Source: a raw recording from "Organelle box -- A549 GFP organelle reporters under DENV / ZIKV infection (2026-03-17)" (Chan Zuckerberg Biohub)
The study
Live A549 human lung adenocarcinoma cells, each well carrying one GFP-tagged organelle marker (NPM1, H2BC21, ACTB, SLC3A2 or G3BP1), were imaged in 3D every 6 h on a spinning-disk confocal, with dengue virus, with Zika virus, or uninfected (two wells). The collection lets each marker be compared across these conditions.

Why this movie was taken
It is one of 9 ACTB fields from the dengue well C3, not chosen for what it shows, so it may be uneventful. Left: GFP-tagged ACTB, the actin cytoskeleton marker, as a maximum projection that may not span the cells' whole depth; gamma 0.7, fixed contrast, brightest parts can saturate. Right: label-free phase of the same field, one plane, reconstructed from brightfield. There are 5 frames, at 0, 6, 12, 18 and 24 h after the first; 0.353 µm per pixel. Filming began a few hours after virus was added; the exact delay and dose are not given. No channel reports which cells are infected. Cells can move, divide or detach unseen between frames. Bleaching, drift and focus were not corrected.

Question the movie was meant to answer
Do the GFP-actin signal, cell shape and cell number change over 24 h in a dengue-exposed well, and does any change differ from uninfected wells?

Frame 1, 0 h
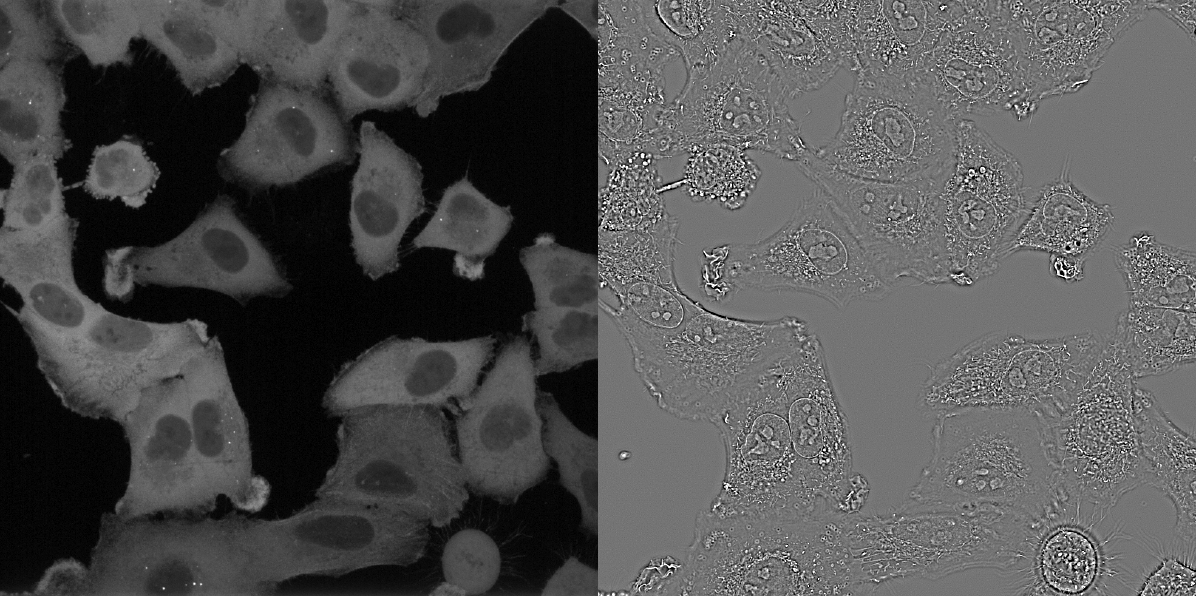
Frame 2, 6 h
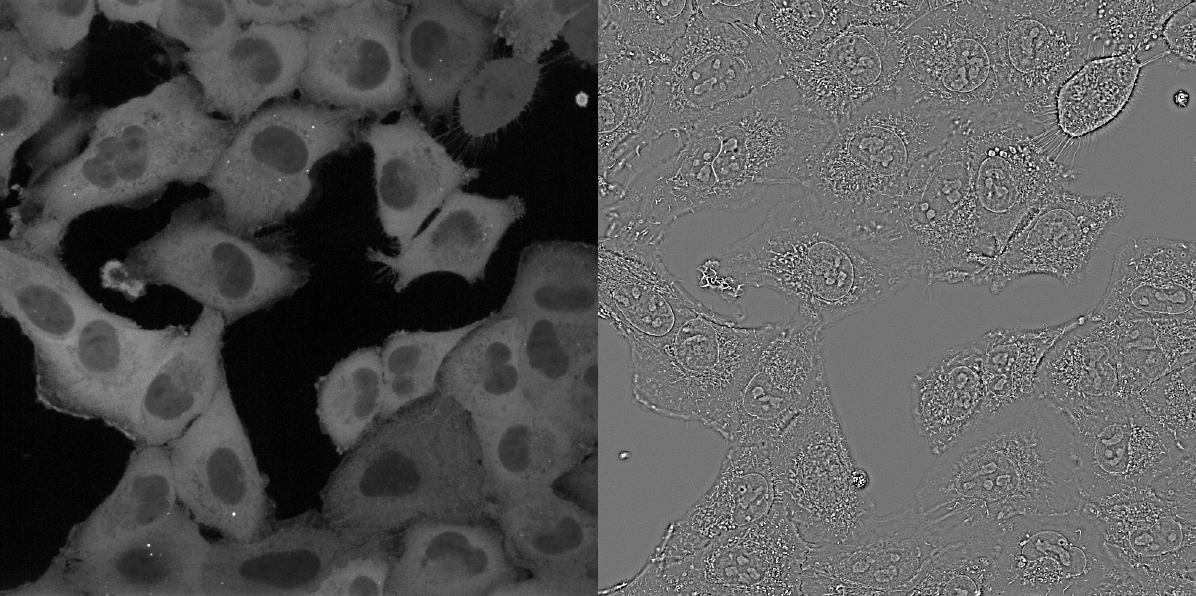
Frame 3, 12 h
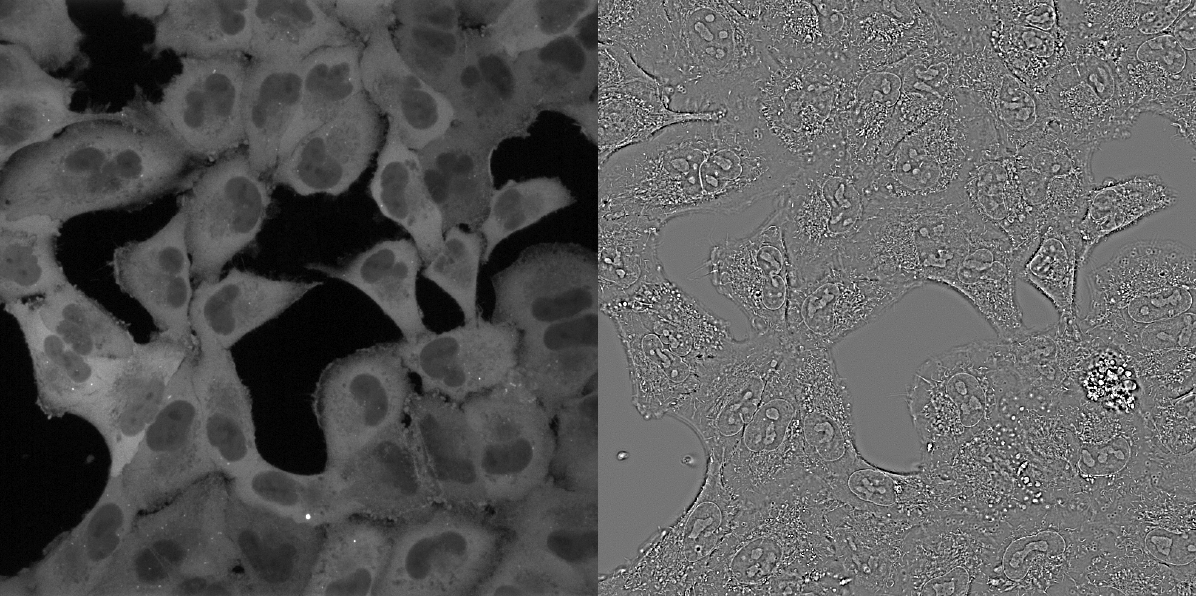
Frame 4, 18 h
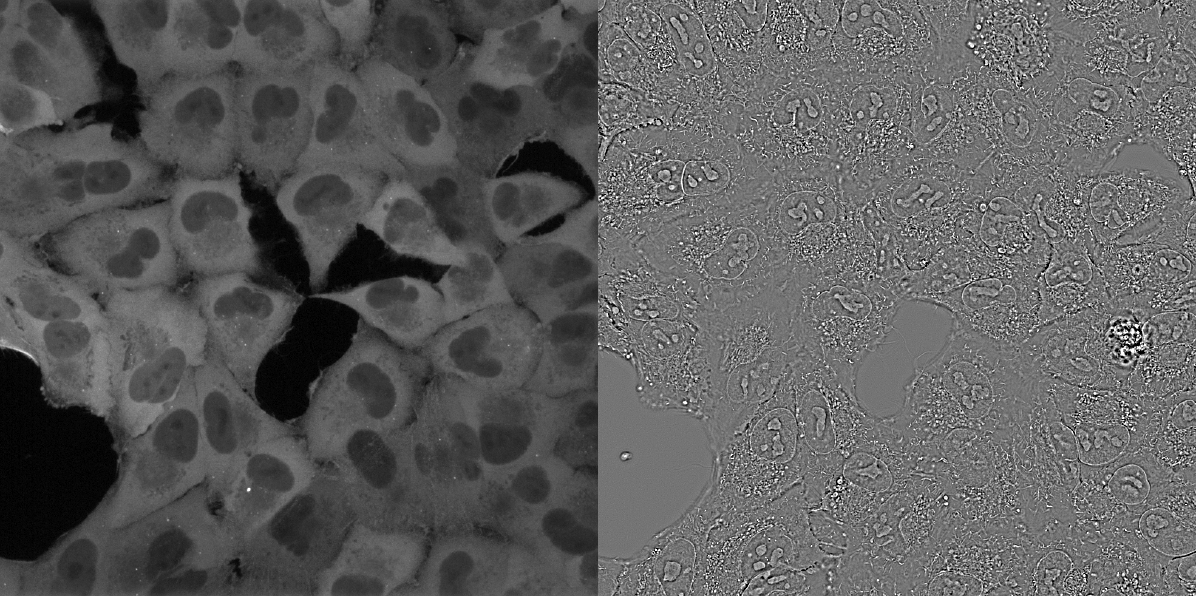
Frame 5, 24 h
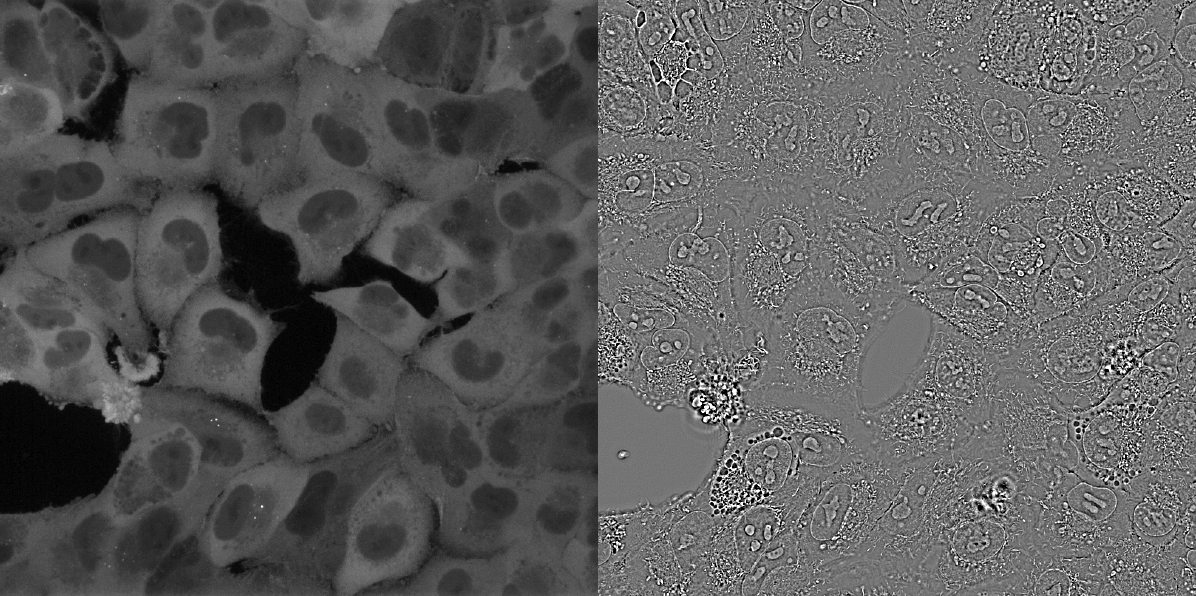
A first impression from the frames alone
Perinuclear, GFP-ACTB-excluding vacuoles appear within one 6 h interval. Frame 5 shows at least three cells with clusters of round, phase-dark vacuoles packed around or along one side of the nucleus, as holes in the GFP-ACTB cytoplasm. No comparable clusters are evident in frames 1-3. The earlier notes report similar cells in two other dengue fields and none in three uninfected fields. Swollen ER (paraptosis-like), swollen endosomes and macropinosomes would all exclude cytosolic actin, so the compartment is unknown. The affected cells are still spread, so vacuolation is not simply late-stage detachment. A link to infection is inference: one well was examined and there is no infection marker.

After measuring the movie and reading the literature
Fluid-filled bubbles appear in some dengue-exposed cells
By the last frame, three clear examples of still-spread lung cells in this dengue-exposed field have filled with round clear holes that were not there six hours earlier; similar cells were seen in two other fields of the same well and one Zika field but not in two uninfected fields, too few wells to show that virus is the cause.

No test available here can show that the affected cells are infected or which compartment swells: there is no infection, ER, lysosome or fluid-uptake marker, and each virus has one well. What follows is a morphology with limited controls.

At 24 h, three still-spread cells in this dengue-exposed field carry clusters of round holes, seen in GFP-actin and in the separate single-plane phase image. None of the three places shows them at 0-18 h. In the left-gap cell they pack beside the nucleus; in the upper-left cell they line the rim, so "perinuclear" fits only partly; in the right-lower cell they are small and weak in GFP. A maximum projection tends to fill holes and so is unlikely to have made them, but it can hide them, as can one phase plane.

The holes are dark in phase where nucleoli are bright, which argues for watery content over lipid (inference). Segmented objects have median diameters near 1.5-1.6 µm, with ordinary texture included and the largest holes missed.

By eye, vacuolated cells occur in 3 of 3 dengue fields (one well) and 1 of 1 Zika field, and in 0 of 2 uninfected fields. With so few fields and possible overlap this is suggestive only: p is 1/15 by field and 1/6 by well. Some Zika and DENV_7 spaces may lie between cells. In a partly blind gallery I called 6 of 18 dengue, 3 of 6 Zika and 0 of 12 uninfected crops.

A strict count of compact dark objects rose from 18 to 24 h in the main field (19 to 85), DENV_8 (31 to 72) and Zika (33 to 131). It went against the claim in DENV_7: 28 to 35, less than uninfected2_8 (24 to 38); uninfected1_5 went 27 to 24. Looser measures overlapped between wells. Confluence alone is unlikely, since late empty area was similar.

My best reading is virus-associated vacuolation, about 60%. Swollen ER and macropinosomes or endosomes are about equally plausible. A well effect, chance in two control fields, or a response to dying neighbours remain open. Zika is known to cause ER-derived, paraptosis-like vacuolation, and dengue coculture vacuolates blood monocytes; the main Zika paper could not be opened. What may be new is only its occurrence in dengue-exposed A549 cells. The record reports nothing on it.

The deciding test is blind per-cell counting in all fields and replicate wells, then antigen staining with ER, LAMP1 and dextran labels. Equal vacuolation in uninfected wells would refute a virus link; equal vacuolation in antigen-negative neighbours would refute a direct effect.

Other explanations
1. Well or inoculum effect unrelated to replication, about 25%: for, one well per virus; against, appears in both virus wells, neither control field, and late. Not excluded.
2. Ordinary low-frequency vacuolation missed by chance in two control fields, about 15%: for, few cells per field and only 2 of 18 control fields opened; against, 4 of 4 exposed fields.
3. Macropinosomes or swollen endosomes/lysosomes, about 40% as the compartment and compatible with a virus cause: phase-lucent rim-lying holes fit; no dextran or marker test.
4. Secondary response to cytokines or dying neighbours, about 20% (a route within a virus link): debris touches the left-gap cell, and bright patches lie near the upper-left and DENV_8 cells, so proximity does not exclude it.
5. Gaps between overlapping cells: may explain some Zika and DENV_7 spaces; not the left-gap or upper-left cells in the main movie, whose holes lie inside cytoplasm.
6. Lipid droplets, below 5%: expected bright in this phase contrast, where nucleoli are bright (established optics).
7. Projection, focus or display, below 3% for the clear cells: a maximum projection tends to fill holes, not create them, and the separate single-plane phase image shows the same holes. But projection and the single plane can hide vacuoles, controls included, so absence is weaker evidence than presence.
8. Confluence or time alone, about 8%: similar late empty area in controls. Rivals overlap; figures do not sum to one.

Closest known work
Nearest opened for dengue: PMC8121593 (passages): dengue coculture of whole blood, vacuolated monocytes at 24 h 82.5% v 24.1% mock, tied to TNF-alpha. Same virus and broad timing; phagocytes, not epithelium.
Nearest opened for the appearance: PMC7508361 (passages): Zika in human primary myoblasts, strong vacuolation by electron microscopy at 48 h, read as paraptosis. Same kind; other virus and cell type.
PMC6971992 (review, passages): Zika ER-derived vacuoles by time-lapse and electron microscopy, inhibited by a PI3K/Akt inhibitor. Same kind; not dengue in A549.
Monel et al. 2017 (PMC5470047): could not be opened; known through the two papers above; may contain a dengue comparison.
Abstracts only: PMC1082913 (dengue 2, huge vacuoles in monocytes); PMC7697661 (Zika, vacuoles in neural progenitors).
Left as new: the timing and appearance in dengue-exposed A549 cells, if the virus link holds.

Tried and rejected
Loose phase-plus-GFP blob detection fired on ordinary organelle-rich cytoplasm in all wells. Dark-area counts at 24 h overlapped: DENV_0 138, DENV_7 92, controls 107 and 96, Zika 307. Cluster detection hit debris, blebs, rims and rounded cells, including all its uninfected hits. The right-sheet aggregate seen at 12-24 h in the main movie looks like granular debris and is not counted as vacuoles. Not done: per-cell counts, automated tracking from 18 to 24 h (identity judged by eye), the remaining listed movies (five-movie limit reached).

